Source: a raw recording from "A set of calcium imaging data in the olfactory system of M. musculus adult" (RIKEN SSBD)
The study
The authors use in vivo two-photon GCaMP imaging at several stages of the adult mouse olfactory system, from sensory neurons to mitral/tufted cells, to compare activity during nasal airflow and during odors.

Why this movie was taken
It is one of a series of short scans of the dorsal olfactory bulb in an anesthetized mouse, recording ongoing activity with no odor listed. GCaMP3 (brighter when calcium rises) reports mitral/tufted cell dendrites in glomeruli. Both panels show the same 509 x 56 µm strip, 0.66 µm per displayed pixel. Top: fluorescence, fixed contrast, lightly smoothed. Bottom: dF/F against the whole-movie mean, 5 µm blur: black no change, red to yellow to white increases, blue to cyan decreases. Blue therefore means below this movie's average, not necessarily inhibition. 120 frames, 0.061 s apart, 0.0 to 7.3 s. Breathing times and airflow condition are not given; no glomerulus is labelled. Motion and bleaching are uncorrected and detector offset is not subtracted. Nobody chose this scan for what it shows; it may be uneventful.

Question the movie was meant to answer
Without a listed odor, does calcium in these dendrites change over the seconds of the scan, and if so where and with what timing?

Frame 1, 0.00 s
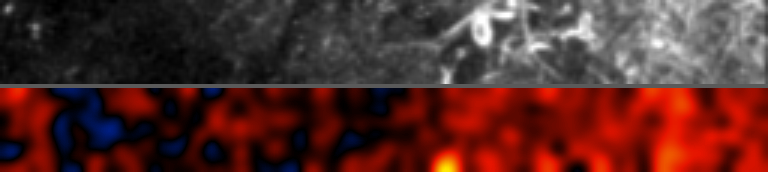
Mitral and tufted cells are the olfactory bulb's output neurons. Each typically sends an apical dendrite into one glomerulus, where its tuft receives glutamate from sensory axons expressing one odorant receptor, while periglomerular and other local interneurons shape the response. Depolarization and spikes admit calcium into these dendrites, so GCaMP3 reports their activity, smoothed over a few hundred milliseconds. Even without odor, many sensory neurons respond to the pressure of nasal airflow, and the bulb has intrinsic activity, so dendritic calcium could rise with breathing or independently of it.

Here one end of the strip holds a dense mesh of labelled dendrites. Distinct fibres cross it between round dark gaps, several about the size of a cell body, so it may be dendrites around or just beneath glomeruli as well as glomerular neuropil. Beside it, thick branching processes surround dark gaps, and a bright ring with a dim centre is probably a tufted cell body whose nucleus excludes GCaMP. Finer, dimmer neuropil follows, up to a dark oblique gap, and the far end is faint, with few resolvable processes.

Calcium signal already sits roughly 8–10% above the movie average in the mesh and thick branches, less in the middle neuropil, and strongest at a small spot beside the thick processes. The faint end is a patchwork of small rises and dips, mostly expected from noise. The broad elevation could be ongoing activity, but a first frame before bleaching would look similar, and tissue motion could produce the spot. Later frames must separate these.

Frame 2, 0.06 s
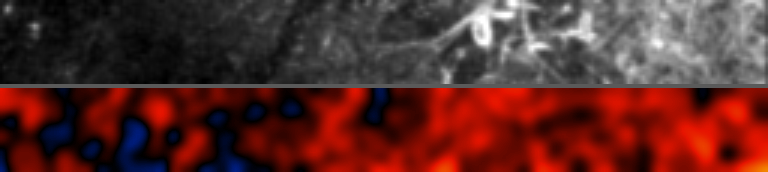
The dendrite-rich part holds its calcium signal moderately above the movie average, with no clear new response in this single 61 ms step. That persistence fits GCaMP3, whose fluorescence typically takes a few hundred milliseconds to fall after calcium drops, but it fits unbleached early fluorescence equally well.

The small spot beside the thick processes loses nearly half of its excess, and the bright point beneath it in the fluorescence dims too, though the site stays above average. Calcium leaving a dendrite should not clear the indicator's signal that fast, so the drop is probably a bit of process shifting through the focal plane, or noise; what remains could still be local calcium. The thin process running from the thick branches toward the faint end is now easier to see, which also suggests a slight shift of the tissue.

Between that process and the faint end, the dim neuropil reads slightly higher, but by no more than the frame-to-frame flicker elsewhere, so it is not yet evidence of dendrites activating.

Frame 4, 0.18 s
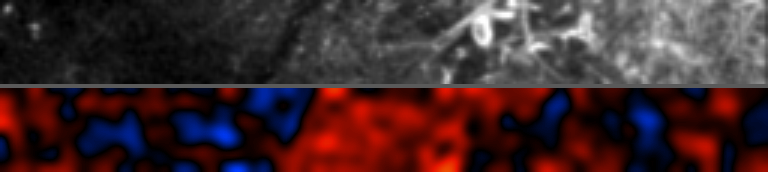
Neighbouring parts of the labelled neuropil now behave differently. In the dense mesh, GCaMP3 signal falls over about 120 ms from moderately above the movie average to a patchwork around it. The dimmer neuropil between the thick branches and the dark oblique gap keeps its elevation and looks slightly higher and more even, ending abruptly along that gap.

Uniform bleaching would not spare one territory, so it no longer explains the early elevation alone. The dendrites of the middle region probably belong to a different glomerulus from those of the mesh, with its own receptor input and timing; the gap may be its border or a vessel. The mesh's fall could be the tail of earlier activity, though it is quick for GCaMP3, and a focal shift could contribute. Below average here need not mean inhibition.

The small process below the ring-shaped cell stays roughly 10–20% above average with flicker on top. The flicker favours noise or slight motion, but the persistence leaves a local calcium elevation possible.

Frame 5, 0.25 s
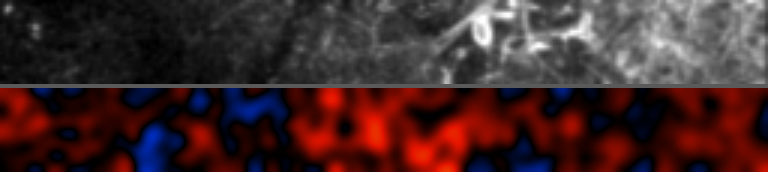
The dendrites of the middle region keep their raised calcium signal for another 60 ms, now in a patchier form. GCaMP3 fluorescence is highest in the dim neuropil just below the thick branches, around the small bright process there, while a patch nearer the branches returns to average. Calcium in a shared dendritic field should not reshuffle this fast, so the patches are mostly noise on a steadier elevation. The process keeps its shape and position, which argues against a large sideways shift, but it is less elevated than its surroundings, so slight defocus spreading its light remains possible.

The dense mesh is again mostly just above average, with fewer dips. That weakens my earlier reading of its fall as the tail of a response; it was probably at least partly fluctuation. The middle region still exceeds it, so different input to the two territories remains plausible, but no dendrite has shown a clear onset.

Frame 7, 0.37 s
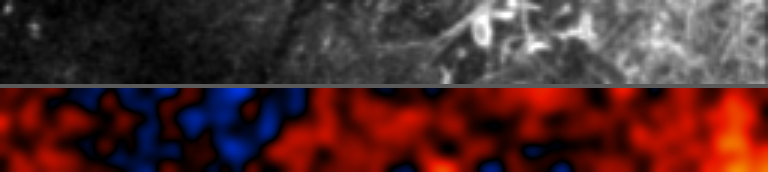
Dendrites at the outer end of the dense mesh now take up calcium again after the dip near 0.18 s. Their GCaMP3 signal, about 4% above the movie average at 0.25 s, jumps to about 11% within one 61 ms step, strongest across the outermost 30–40 µm, then holds and strengthens slightly in the next frame. A quick rise that persists is what calcium entry during a burst of receptor input or spiking should produce, and a patch this broad suggests many processes active together. The same dendrites were nearly as high at 0.06 s, so this is probably the second of two activations about 0.3 s apart, not the scan's first onset; that spacing is near the breathing interval of about 0.41 s reported for anesthetized mice (PMC7378796), though two rises cannot establish a rhythm. The mesh nearer the thick branches rises less, so treating the mesh as one territory was probably too simple: its outer part may be more strongly driven. Fine texture there also shifts a little, so focal motion remains possible.

The middle dendrites stay elevated without a matching step, so the rise is not field-wide brightening.

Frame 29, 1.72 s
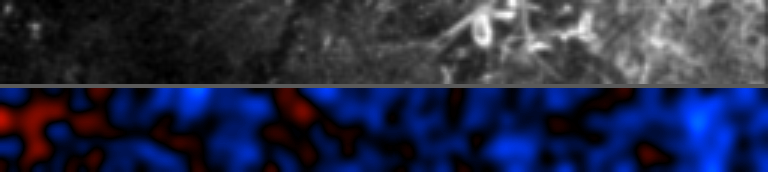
The labelled dendrites lose their early calcium elevation, and the dense mesh does so in a series of pulses. After 0.37 s its GCaMP3 signal peaks again at 0.74, 1.16 and 1.53 s, each time falling back over about 0.2 s, while the level beneath declines until most dendrites are below the movie average at 1.72 s. Pulses about 0.4 s apart match the breathing interval reported for anesthetized mice, 0.41 s (PMC7378796), in which tufted cells commonly show calcium rises locked to inhalation even without odor. Airflow-driven input is therefore a good explanation, though breathing could also move the tissue in and out of focus.

The middle dendrites behave differently. Their signal stays about 4–6% up until roughly 0.9 s, then drops below average by 1.35 s with only weak pulses, and their sharp border at the oblique gap disappears. A prolonged activation ending in calcium clearance would fit; early bleaching could add to the wider fall. Processes just across the gap are raised from about 0.55 to 1.1 s, so they do not simply follow either territory.

A straight thin process crossing the mesh becomes distinct from about 0.55 s and stays so. Its neighbours do not brighten with it, so it has probably drifted into focus or carries its own calcium. The thick branches and ring-shaped cell keep their form and place. Below average here probably means quieter dendrites, not demonstrated inhibition.

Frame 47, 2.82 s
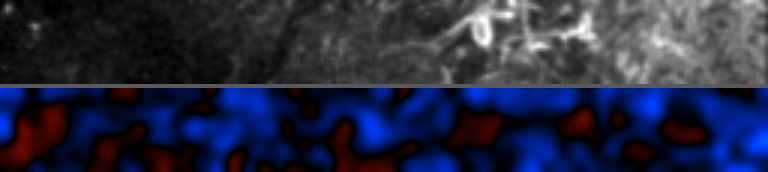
The dense mesh keeps pulsing. Its GCaMP3 signal peaks near 1.84, 2.27 and 2.57 s and dips near 2.02, 2.45 and 2.82 s, continuing the roughly 0.37–0.4 s beat seen since the start. The inner mesh averages about 3% above the movie mean between 1.8 and 2.65 s, so it is not quiet, whereas the outer mesh averages about 2% below it. The thick branches join the 2.27 s pulse. Recurrence at this spacing makes noise an unlikely cause: the tufts probably receive input, and admit calcium, once per breath. Axial movement with each breath could mimic this, and no breathing trace is available to separate the two.

The middle dendrites stay about 2–4% below average with little pulsing of their own. Field-wide brightening would not spare them, so either they are less strongly driven by airflow or they move less. Dim neuropil beyond the oblique gap rises weakly from about 2.3 to 2.5 s, too slightly to interpret. Overall the dendrites fall no further over this 1.1 s, so steady bleaching alone is unlikely to explain the earlier drop. The movie ends this stretch in one of the mesh's troughs, which makes the field look quieter than it has been.

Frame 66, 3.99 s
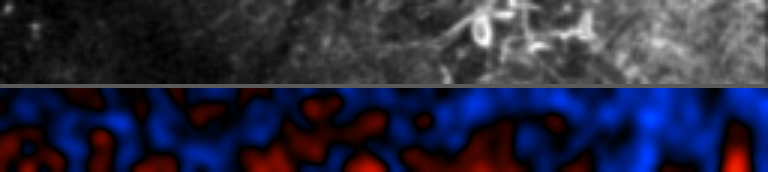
The middle dendrites show a clear new activation. Their GCaMP3 signal climbs from about 2% below the movie average at 2.88 s to 5% above by 3.00 s, holds until about 3.2 s and fades over the next few hundred milliseconds. A rise within two or three frames and a slower fall is what calcium entry followed by GCaMP3 decay should produce, and the neuropil's fine texture stays nearly the same, so a focal shift is less likely. Neuropil just beyond the oblique gap rises from about 3.06 s, slightly later, and stays up until about 3.5 s. Nothing tells whether the two share an input; intrinsic bursting or stronger receptor drive could start such an event.

The dense mesh keeps its beat, with peaks at 3.00, weakly near 3.3 and at 3.74 s, and troughs at 3.62 and 3.92 s, on a level now mostly below average. A fall over 100–200 ms is therefore part of its pulse cycle, which calcium, breathing motion or both could carry.

The straight process in the mesh fades from about 3.0 s, probably slipping out of focus. At the outer end of the mesh a site about 20 µm across is raised from about 3.7 s and stronger at 3.99 s. A few tufts or a local process may be taking up calcium there, but slight movement at the strip's edge could also bring bright tissue into view.

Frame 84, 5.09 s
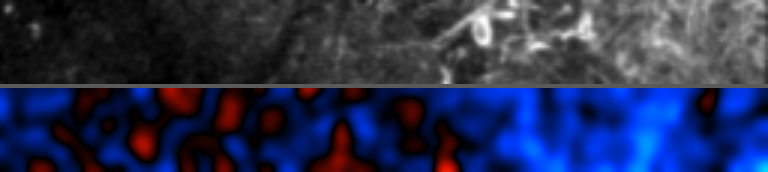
The dense mesh reaches its lowest calcium level of the scan so far, but its dendrites still pulse. Peaks at 4.11, 4.41 and 4.84 s and troughs at 4.29, 4.60 and 5.09 s continue the beat, on a level about 4–5% below the movie average. Less receptor drive or spiking than early on would fit the low level, and slow bleaching could add to it, showing most where fluorescence is bright because detector offset mutes dF/F in dim tissue. The 5.09 s frame is a trough, so it exaggerates the quiet.

At the outer edge the rise does last. The small site stays mostly raised until about 4.2 s, and the whole outer edge is up by 2–5% between 4.35 and 4.48 s while the inner mesh is well below average; it ends by 4.6 s. Those dendrites may be active on their own, though edge motion remains possible.

The middle dendrites decline steadily from about 4.2 s to 8% below average at 4.60 s, then return to average within two frames. The ring-shaped cell dips over the same time. The slow fall could be reduced activity and the quick return renewed calcium entry, but the mesh is also in a trough at 4.60 s, so a focal shift may contribute.

The process below the ring-shaped cell climbs above average from 4.78 s and stays raised. Over several frames a local calcium rise is more credible than flicker, but it lies at the strip's edge, where movement could mimic it. A rise in the faint neuropil at 4.97–5.03 s is brief.

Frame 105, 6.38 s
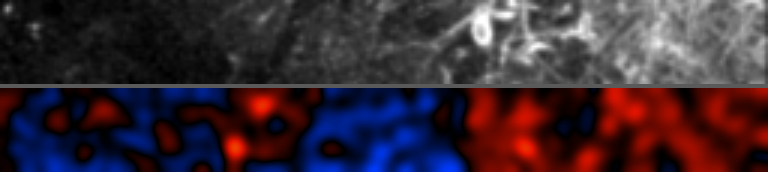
The neuropil beyond the oblique gap switches on together, the clearest single calcium candidate so far. Its GCaMP3 signal jumps at 5.27 s across about 130 µm, stays raised for about 0.4 s and is gone by 5.70 s, stopping sharply at the gap while the middle dendrites beside it do not rise. Displayed dF/F averages 4–6% and raw fluorescence about 12–16%. An area near the size of a glomerulus acting alone suggests a shared burst of receptor input or synchronous tuft activity, and the gap probably marks a border between glomeruli. The texture there is as similar before and during the event as before and after, which argues against a focal shift; the fairly abrupt end is the least calcium-like feature.

The process below the ring-shaped cell stays raised until about 5.64 s, peaking between 5.15 and 5.40 s, then falls below average. This slow rise and fall could be local calcium or gradual defocus.

The dense mesh climbs out of its low state while keeping its beat: weak peaks at 5.27 and 5.64 s are followed by stronger ones at 6.01 and 6.38 s, with troughs at 5.39, 5.76 and 6.19 s. Bleaching cannot restore fluorescence, so it did not set the earlier low level alone. Breath-by-breath input riding on a slow change in excitability would fit, but the last peak also covers the ring-shaped cell, thick branches and parts of the dark gaps, so focal motion may contribute.

The middle dendrites stay about 4–5% below average from 5.7 to 6.38 s, which rules out field-wide brightening. Two small processes beyond the gap are distinct from about 6.1 s; they probably moved into focus.

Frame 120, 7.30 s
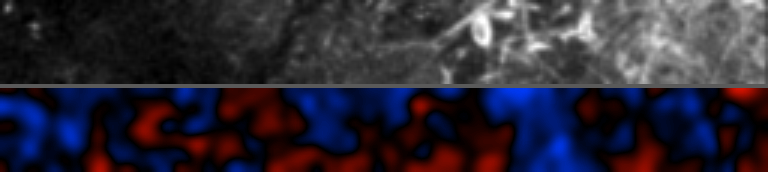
The dense mesh goes through two more cycles and ends near its average. Its GCaMP3 signal dips at 6.56 s, peaks at 6.74 s, dips at 6.93 s and peaks again at 7.11 s, climbing from the outer part at 6.99 s and largely gone by 7.24 s. The fall is only about 4% on a standing signal, so it does not require complete calcium clearance; a partial fall with each cycle is compatible with GCaMP3, and focal motion could still add to it.

These are the latest of some 19 evenly spaced peaks since 0.37 s, 0.37 s apart on average. That is close to the breathing interval of anesthetized mice, about 0.41 s (PMC7378796), and bright and dim parts of the mesh rise and fall by nearly the same fraction, as a shared calcium signal would but as a sideways shift would not. Airflow-driven input is the likeliest driver; without a breathing trace, rhythmic movement in depth cannot be excluded. The outer edge stays raised from about 6.7 s to the end, pulsing on a higher level.

The middle dendrites leave their low state with a brief rise of 3–4% at 6.80–6.87 s, beginning at the oblique gap and back to average by 6.93 s. It follows the mesh's 6.74 s peak by one or two frames, so they may receive the same rhythm later or respond separately; one event cannot decide.

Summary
Mitral and tufted cell dendrites receive sensory-axon glutamate; depolarization admits calcium, which GCaMP3 reports with a decay of a few hundred milliseconds. Airflow and intrinsic bulb activity can drive them without odor.

Here the dense mesh of dendrites pulses throughout the scan, about 2.7 times a second, each pulse swinging its signal by about 6% from trough to peak. The thick branches follow more weakly, and the middle dendrites and faint end barely take part. Beneath the pulses the mesh starts high, falls below the movie average by about 1.4 s, is lowest near 5 s and recovers from about 5.6 s. Bleaching cannot produce that recovery.

Other territories show separate, slower events. The middle dendrites stay raised until about 0.9 s, rise again at 3.0–3.2 s and sink to a brief low at 4.6 s. The neuropil beyond the oblique gap rises together at 5.27–5.64 s, ending sharply at the gap. Single fine processes fade in and out over seconds, probably from slow drift in depth.

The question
Yes: GCaMP3 fluorescence in these dendrites changes without a listed odor, in two ways. The mesh has a regular rhythm with peaks about 0.37 s apart, close to the 0.41 s breathing interval of anesthetized mice, in which tufted cells lock to inhalation without odor (PMC7378796). Three other scans in this series show the same rhythm at about 2.7–2.9 Hz, much stronger in some glomeruli than in neighbours and, in one scan, about a quarter cycle apart between two regions, which shared motion would not easily produce. Here the pulses are smaller and more symmetric, so movement in depth may contribute. On top of this come irregular rises lasting about 0.3–0.5 s in the middle dendrites and beyond the gap, the best local calcium candidates. Without a breathing trace, the link to airflow is likely but not shown.

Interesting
1. The mesh's 2.7 Hz rhythm is probably breathing-coupled input through airflow-sensitive sensory neurons. Moderate confidence: it lasts the whole scan, but breathing can also move tissue. Record breathing and a calcium-insensitive red marker, then block nasal airflow while the animal breathes through a tracheal tube.

2. The neuropil on either side of the oblique gap activates separately: the middle early, the far side alone at 5.27–5.64 s. They are probably different glomeruli. Moderate confidence, because texture stays stable during the events and the border recurs. Map glomeruli with odors, then compare spontaneous events across many scans.

3. The mesh's slow fall and recovery, and the outer edge's high level early and late, could reflect changing network excitability, perhaps from local inhibition or centrifugal input. Low confidence, because a fine process in the mesh appears and vanishes on a similar time scale, suggesting axial drift. Image longer in a volume, with breathing and field potential recorded.

